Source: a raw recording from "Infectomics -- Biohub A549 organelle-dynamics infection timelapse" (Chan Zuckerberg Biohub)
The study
Live A549 human lung adenocarcinoma cells carrying fluorescent reporters were filmed in 3D on Mantis, a correlative label-free and light-sheet microscope. There were three conditions: uninfected (well B2), dengue virus at MOI 5 (B3) and Zika virus at MOI 5 (B4), with 81 fields each. Seeding density is listed as 200000 cells.

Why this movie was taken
It is one of the Zika fields (well B4) in a collection made to record cell and organelle dynamics with and without infection; it was not chosen for what it shows and may be uneventful. Left: fluorescence, green = CAAX-mScarlet (plasma membrane), magenta = H2B-IFP (nucleus). Right: label-free phase of the same field, one plane. No channel reports which cells are infected. 11 frames, 120 min apart, 5 to 25 h after infection (taking the archive's 'hours post perturbation' as the first frame); virus addition is not filmed. 0.260 µm per pixel. Fluorescence is a projection that may not span the cells' whole depth, shown with gamma 0.7 and fixed contrast; the brightest parts can saturate. Bleaching, drift and focus are uncorrected. Fields of one well can overlap, so they are not independent replicates.

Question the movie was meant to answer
What, if anything, changes in the number, shape, membrane and nuclei of cells exposed to Zika virus over this period, and does it differ from uninfected or dengue-exposed wells?

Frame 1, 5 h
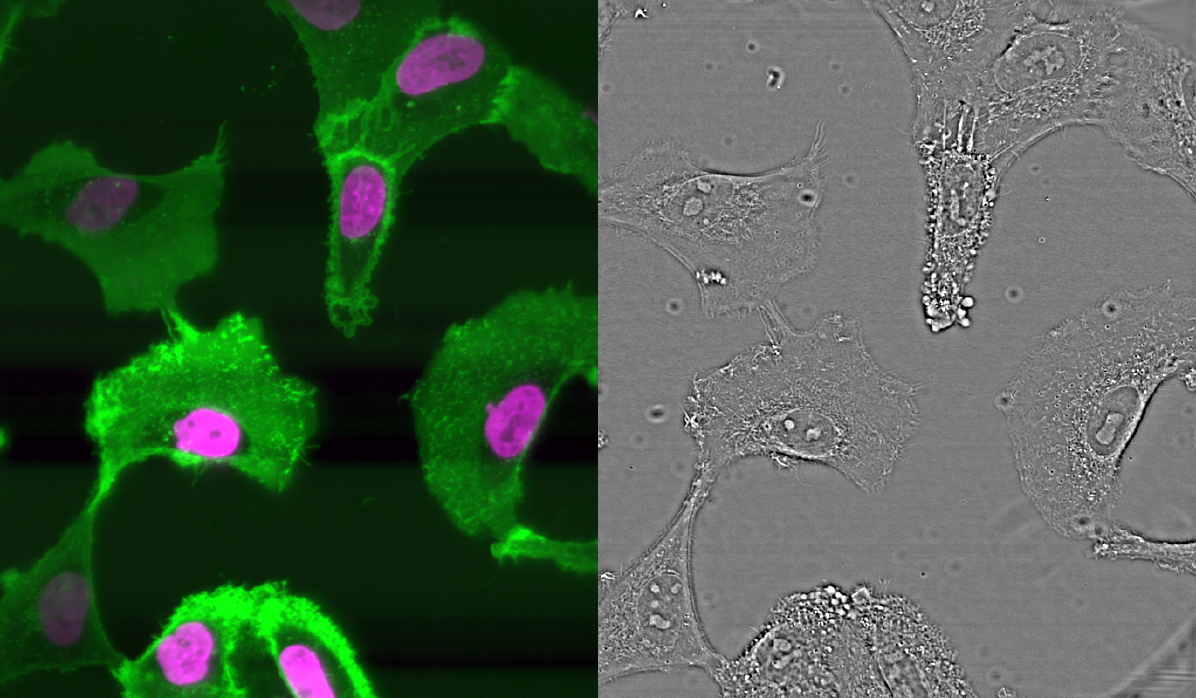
These A549 cells are flat, migratory lung carcinoma cells. Actin polymerisation pushes their lamellipodia forward while myosin contraction draws in the rear. CAAX-mScarlet, anchored by its lipid tail, outlines the plasma membrane and its ruffles, and H2B-IFP marks chromatin. From other work, Zika enters by endocytosis, copies its RNA on remodelled ER membranes, and usually releases progeny from roughly 12 to 24 h, with death often later. Neither reporter sees virus or ER, so the film tests for downstream effects on shape, adhesion, division and survival.

At 5 h the population looks largely healthy and sparse, with about ten whole or partial cells in interphase. Most nuclei are smooth ovals, and nucleoli appear as gaps in H2B and as compact bodies in phase. Two are already irregular: a small bright H2B body lies against one pole of the central nucleus, and the right-hand nucleus carries a tiny bud. Either could be a nuclear bleb or a micronucleus left by an earlier faulty mitosis, which is common in cancer lines, so both may predate any Zika effect. Most cells are well spread; the central one carries ruffles and short membrane protrusions, and thin strands link it to its neighbours. Its far stronger reporter signal than the cell above probably reflects unequal transgene expression.

The exception is a narrow cell whose free end carries rounded membrane blebs, although its nucleus is intact. Contractile tail retraction or early stress could explain this; so early, blebbing alone cannot be assigned to Zika. The lower pair is thicker and granular, perhaps less spread.

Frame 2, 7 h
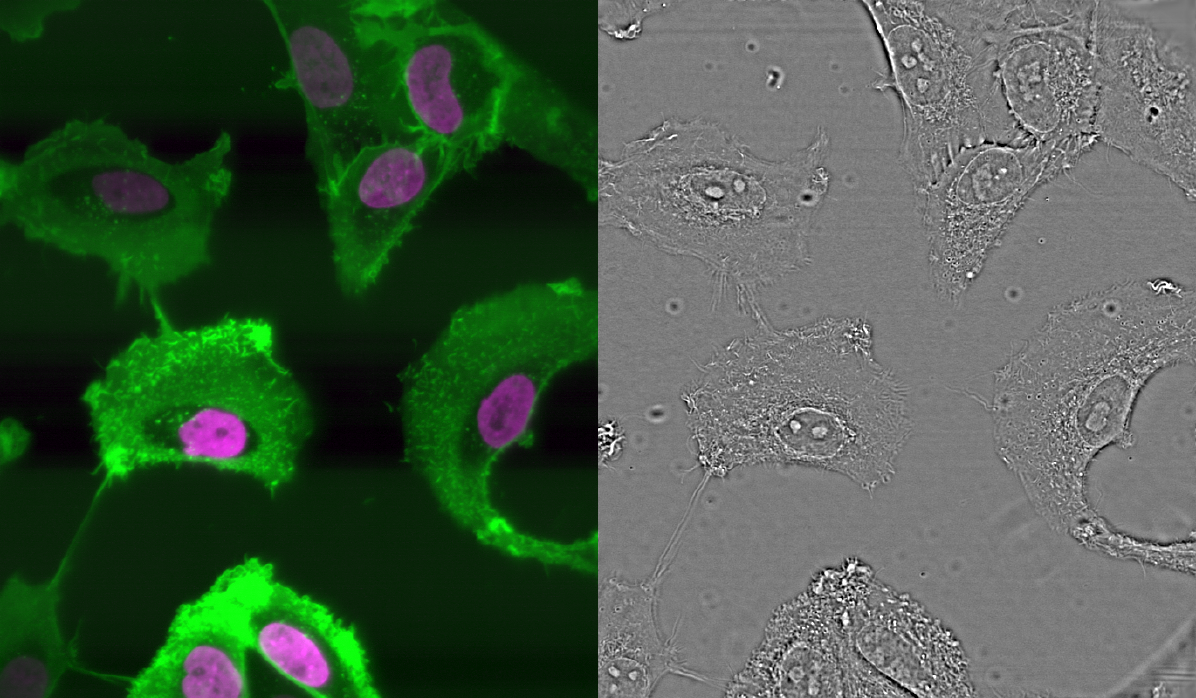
The cell that was blebbing has recovered. Its membrane is smooth again, it has spread into a wedge against its upper neighbours, and its nucleus is a fuller oval. Blebs form where membrane detaches from the actin cortex, and they are withdrawn when actin and myosin reassemble beneath it. Recovery within two hours argues against apoptosis and fits a transient contractile episode. The cell has also pulled its free end in toward the group, which supports tail retraction.

Elsewhere the cells keep migrating. The lower-left cell has moved away from the central one, drawing their broad tapering link out into a thin tether, so adhesion there outlasts the separation. The right-hand cell holds a crescent, its convex edge advancing slightly while its rear arc stays taut, probably under actomyosin tension. The lower pair gathers dense membrane folds where the two cells meet.

No cell divides or dies, and the visible nuclei remain intact. That says nothing about whether Zika is already replicating.

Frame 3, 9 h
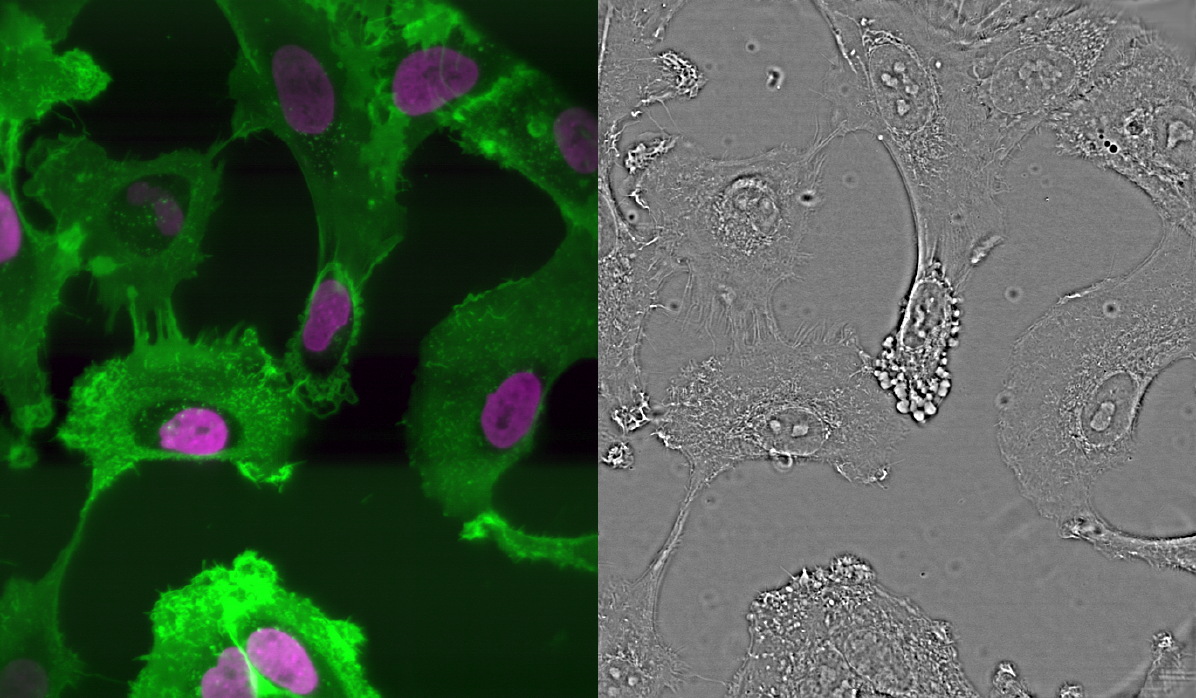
The cell that had recovered is blebbing again, so its earlier smoothing was a pause rather than a lasting recovery. Hollow CAAX-lined blebs crowd its free end, consistent with membrane repeatedly detaching from a contracting actin cortex. Its body has narrowed and its nucleus has moved toward the central cell; it may be squeezing forward or being displaced by the neighbour spreading behind it. The nucleus is indented but unfragmented, so apoptosis is not evident.

The upper-left cell's smooth oval nucleus has become bent and lobed, curving around a perinuclear zone of CAAX puncta, probably endosomal or Golgi membrane. In other work, Zika replication vesicles gather on one side of the nucleus in A549 cells, but that was scored at 24 h [PMC13288479], so at 9 h crowded organelles or migration forces are likelier causes. Neither reporter separates these.

Cells have moved in from the left and contacted this cell. Several parallel strands now join it to the central cell, showing contact gained as cells converge. No division or death is visible.

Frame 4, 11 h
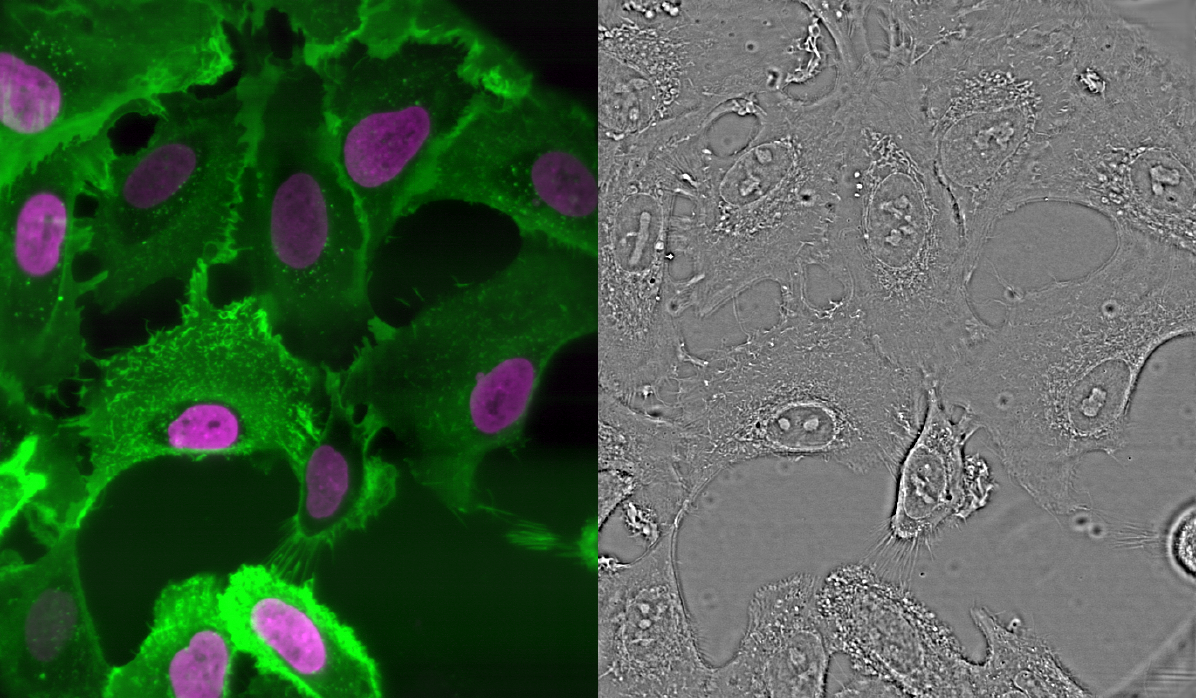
The cells are closing ranks into a loose sheet: lamellipodia from the upper, central and right-hand cells have met, leaving small gaps between them. The upper-middle nucleus has shifted toward the central cell, so whole bodies move with their edges.

The blebbing cell has slipped past the central cell in the direction of its blebbed end. That weakens the tail-retraction reading and fits pressure-driven forward movement or pushing by neighbours. Its blebs have given way to side ruffles and a fan of fine fibres, either probing filopodia or retraction fibres, so its actin cortex has recovered again.

The upper-left cell's lobed nucleus is a smooth oval again. Such reversal favours temporary mechanical deformation over lasting compression by a Zika factory, without excluding infection. The lower pair's nuclei have separated as the cells spread.

At the right edge a rounded cell has appeared, with fibres reaching toward the sheet. It could be entering mitosis or detaching; its chromatin is out of view.

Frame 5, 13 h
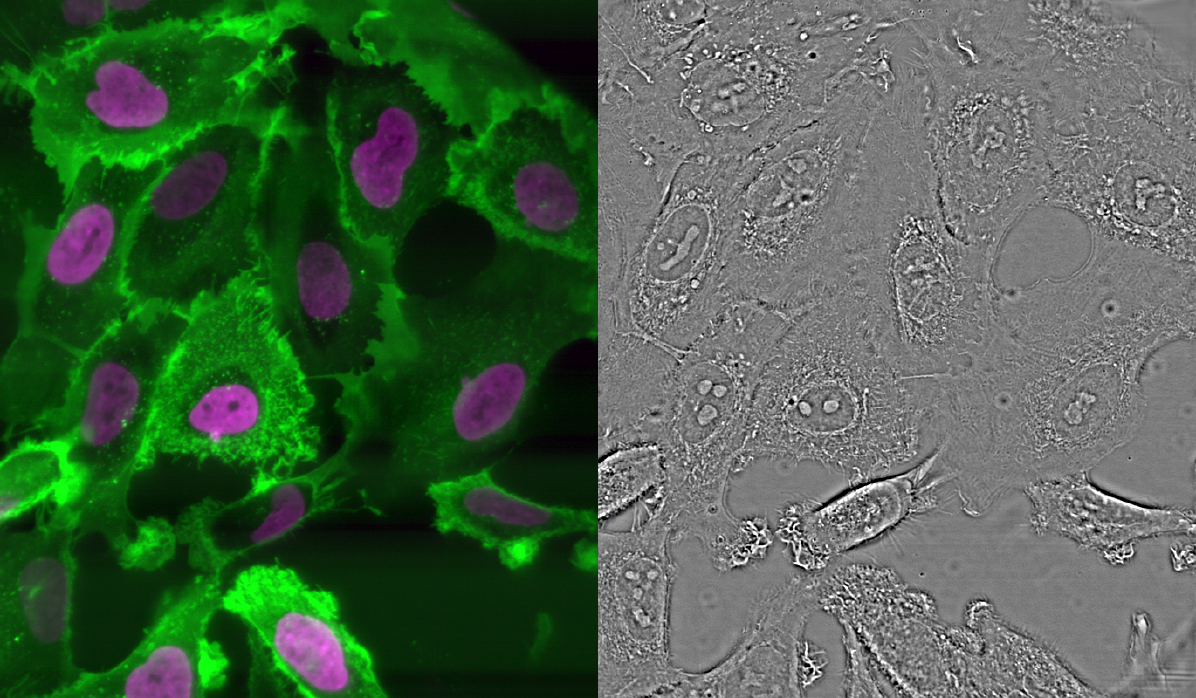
The sheet is sealing by crawling and spreading: the gaps between the upper and central cells have closed, and the rounder gap to their right has shrunk. A cell with an intact nucleus now lies against the central cell's left side, probably having moved in from the left. The central cell has redirected its protrusion. Its taut rear arc, once pressed against the nucleus, has become a ruffled margin extending past it, as if rear tension gave way to actin-driven spreading. The small bright H2B body seen at one pole of its nucleus since 5 h now sits along the lower edge and projects beyond it. The nucleoli have barely turned, so the body has probably slid around the nucleus, which fits a micronucleus lying beside it better than a bleb fixed to its envelope.

The blebbing cell has turned, with a crumpled cluster of ruffles or blebs at its lower-left end and fibres at the opposite end, so its contractile cycles and polarity remain unstable.

The rounded cell at the right edge has spread and shows an interphase nucleus, arguing against detachment; division outside the field remains possible. The upper-right nucleus is now deeply indented, again compatible with migration forces or organelles crowding against it. No death is visible.

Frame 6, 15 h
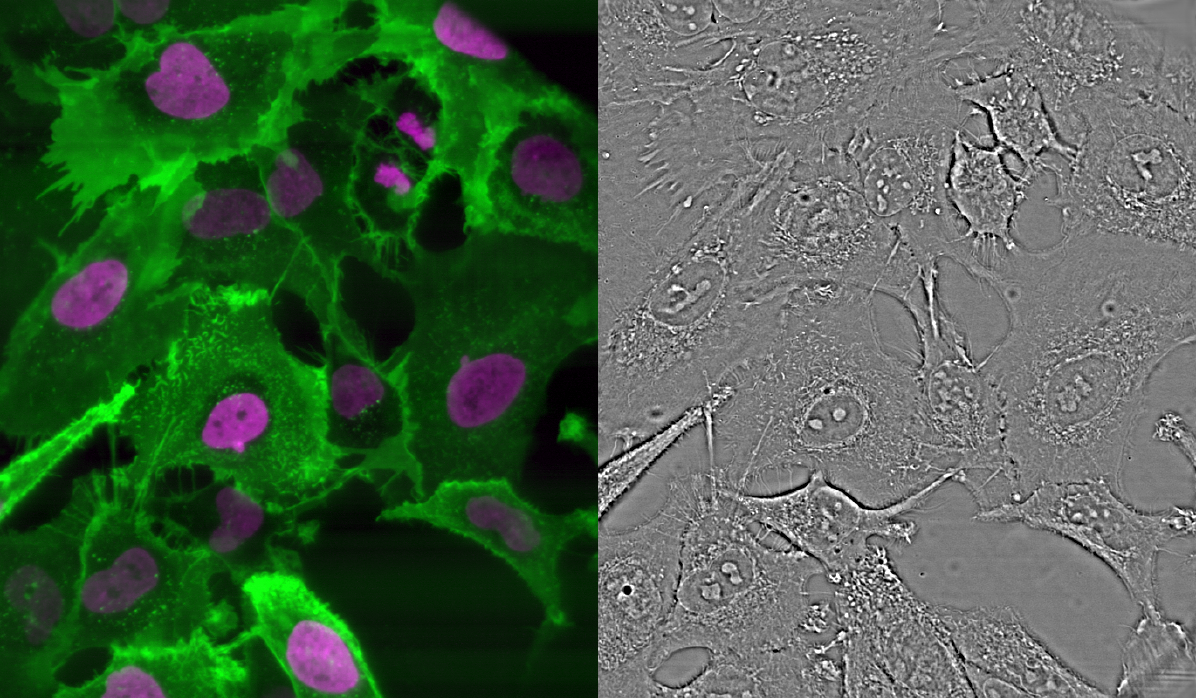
Cells are dividing while the sheet spreads. At the upper right, two compact, bright H2B masses sit in separate small bodies, pinched apart in phase and held by retraction fibres, which fits telophase and late cytokinesis. Their paired arrangement argues against apoptotic fragmentation. The parent was probably the cell with the deeply indented nucleus, which has gone from that spot; that nucleus was therefore compatible with division, though infection remains possible. Mitosis occurred between frames, so its duration is unknown.

The upper-middle cell has probably divided too. Its single dim nucleus is replaced by two smaller ones of similar dimness, each roughly two-thirds of the old area and already about 55 µm apart. One lies up beside the dim upper-left nucleus, the other down beside the central cell, and taut strands run between them, as expected when daughters crawl apart while still tethered. Their parting has reopened two gaps in the sheet.

The central cell has flattened, its dense ruffles giving way to short membrane ridges, perhaps as spreading used up folded membrane. Its small H2B body persists. The blebbing cell now stretches concave-edged arms between attachments, showing renewed adhesion and tension. No death is visible.

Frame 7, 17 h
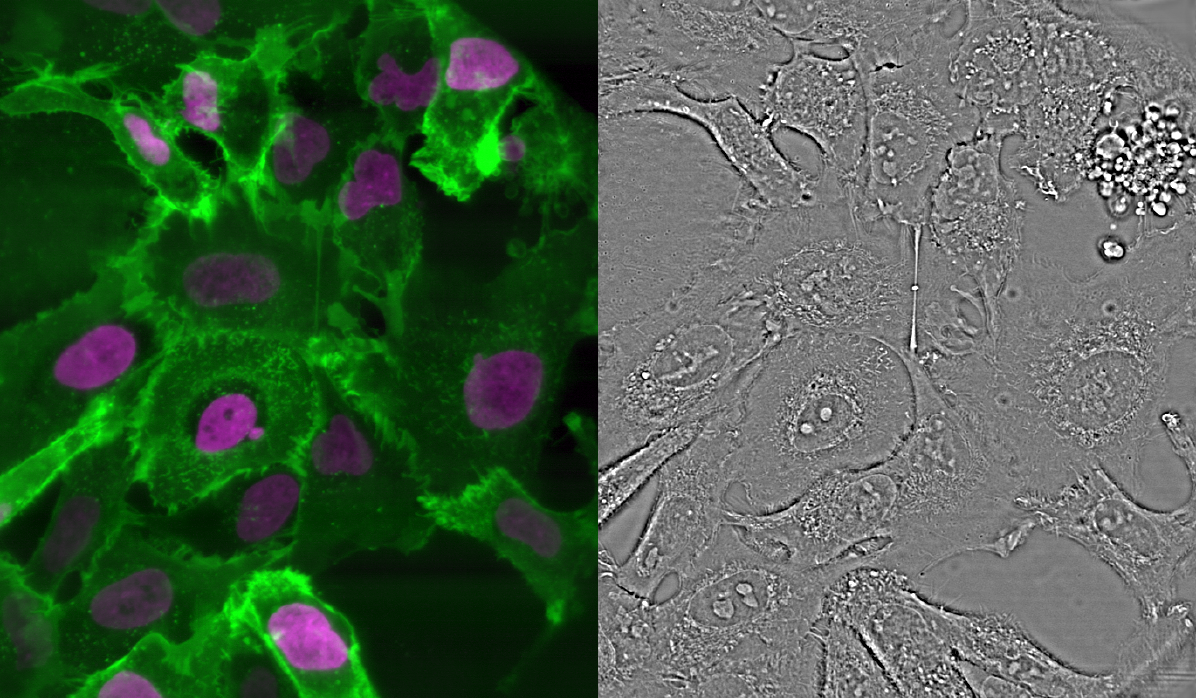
A faulty division and the first clear death now appear together. The strongly labelled cell that crawled in at the upper left has divided: two smaller, bright nuclei replace its large one and its broad lamella has withdrawn. A thin, beaded H2B thread still joins the two nuclei, far brighter than any membrane spill-over, so this is a chromatin bridge: sister chromosomes have not fully separated. In other work such bridges delay abscission and, if unresolved, can make cytokinesis fail [PMC8160109]. Replication stress or ordinary cancer-cell instability could cause one; Zika is only a possibility.

At the upper right, the cell whose oval nucleus lay beside the earlier telophase has collapsed into a cluster of phase-bright, rounded bodies; its nucleus is gone and a small H2B-positive body lies nearby. This fits apoptosis, in which caspases drive blebbing and chromatin breakdown, but one death could equally be spontaneous. The telophase daughters have probably respread as the two lobed-nucleus cells there, since nuclear envelopes often re-form irregularly.

The separated upper-middle daughters are still linked by a long straight strand with a midbody-like bead at its centre, strengthening the reading of a division there, and the gaps between them have resealed. The central cell's small H2B body now stands clear of the nuclear outline on a narrow neck or contact. The repeatedly blebbing cell has spread into the sheet.

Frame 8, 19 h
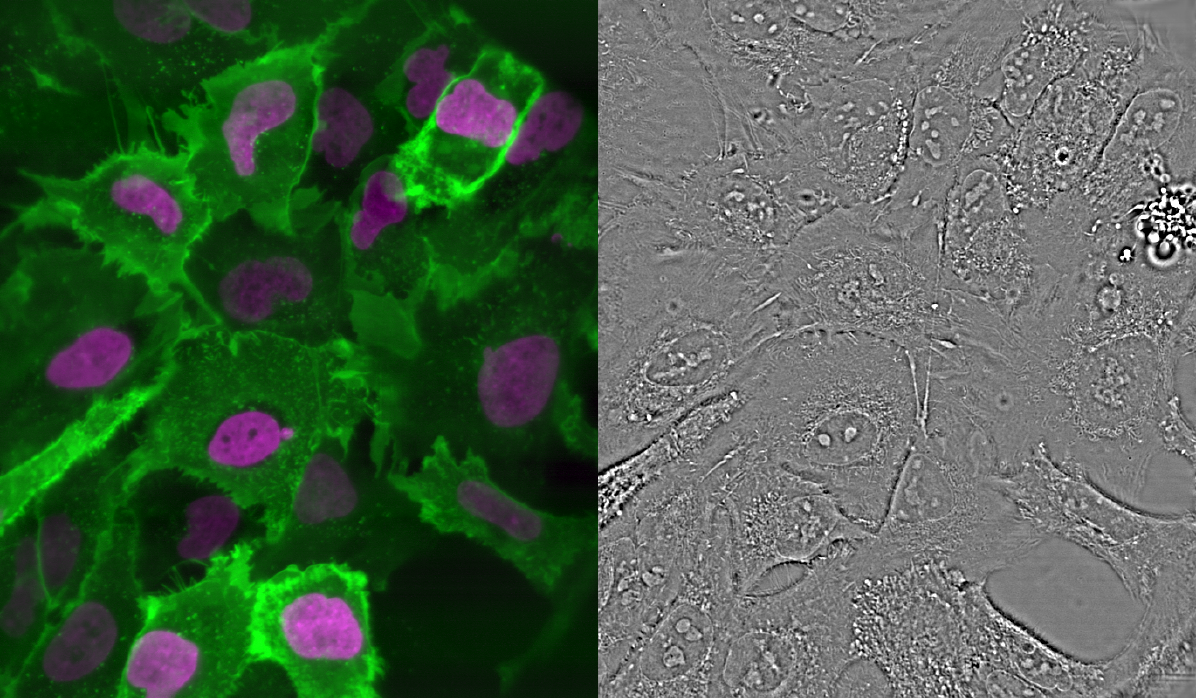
The upper-left pair is returning to interphase. Both cells have re-extended flat lamellae and closed the gap between them, and their compact nuclei have enlarged as chromatin decondenses. The chromatin thread between them is no longer visible; it may have broken, been resolved, or become too thin to see.

Both nuclei are now curved, and the previously oval upper-middle nucleus is kidney-shaped, with CAAX puncta gathered in the hollows of at least two. A centrosome–Golgi–endosome cluster pressing on the nucleus would explain this. Zika-remodelled ER collects at the same site, beside the microtubule-organising centre, in infected A549 cells [PMC13288479], so the timing and place fit, but an earlier bend reversed and neither reporter marks virus.

The dead cell's remains have shrunk to a smaller cluster at the right edge, probably by dispersal or detachment, while neighbours spread into the space. The strongly labelled cell nearby has withdrawn its ruffled front into taut, narrow borders, suggesting contraction.

The beaded strand between the two dim sisters persists but has thinned and lengthened, its bead now lying over a neighbouring cell. Abscission is therefore probably still incomplete some 4 h after these sisters were first seen apart. The central cell keeps its small H2B body, and no new death is visible.

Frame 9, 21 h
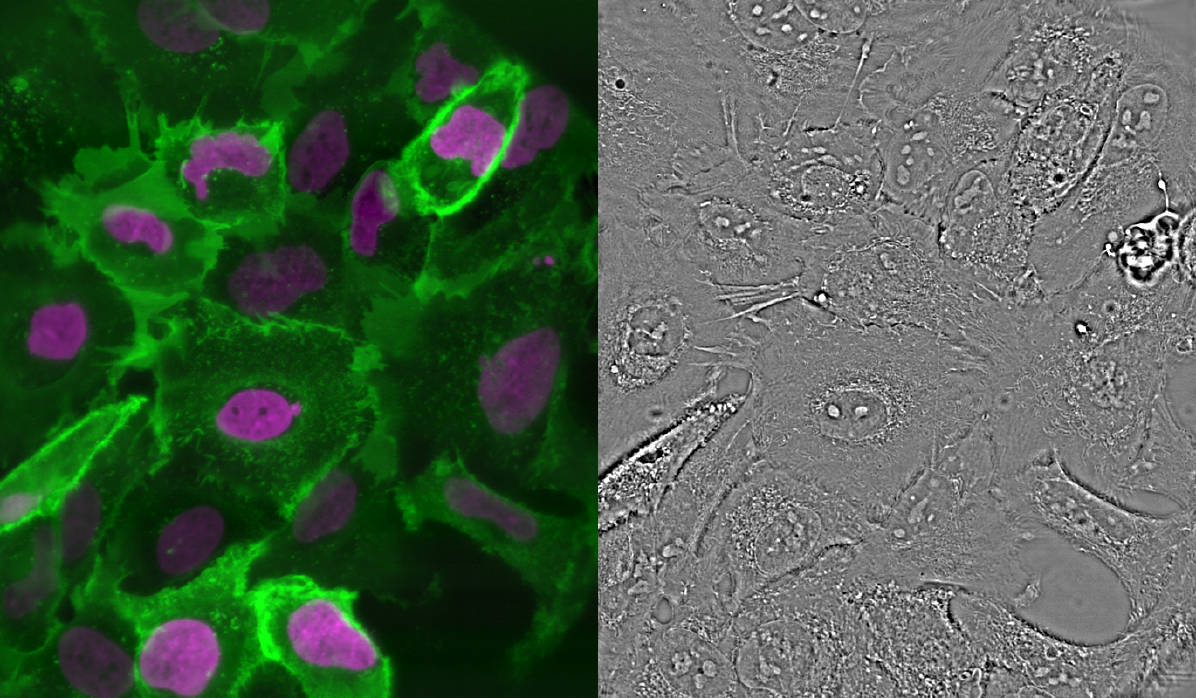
Nuclear shape is now diverging between cells. In the upper-left pair the bends persist: one daughter's nucleus has tightened into an arch around a rounded perinuclear zone, which is ringed by granules in phase, while its body has contracted toward its sister. In contrast, the nucleus below the central cell has relaxed from kidney-shaped to oval, and the upper-middle one is less indented. A lasting bend fits a stable organelle mass, either a centrosome–Golgi cluster or Zika-remodelled ER. Contraction or the earlier chromatin bridge could contribute too, so infection remains unproven. The right-hand nucleus has flattened and broadened from about 230 µm² at 7 h to about 430 µm², while its total H2B signal stayed nearly level, so most of this is probably spreading rather than added chromatin, although bleaching could hide some growth.

The strand between the two dim sisters has lost its bead and is reduced to a hair-thin line, consistent with abscission.

Cells on the left are pulling away from the central cell. The left neighbour has retreated, its nucleus becoming smaller and rounder in outline, and taut retraction fibres mark adhesions that still hold. The narrow, strongly labelled cell below it has withdrawn its tip, opening a small gap. The central cell keeps its small H2B body.

Small H2B fragments remain near the dead cell's compact remains. No new death or division is visible.

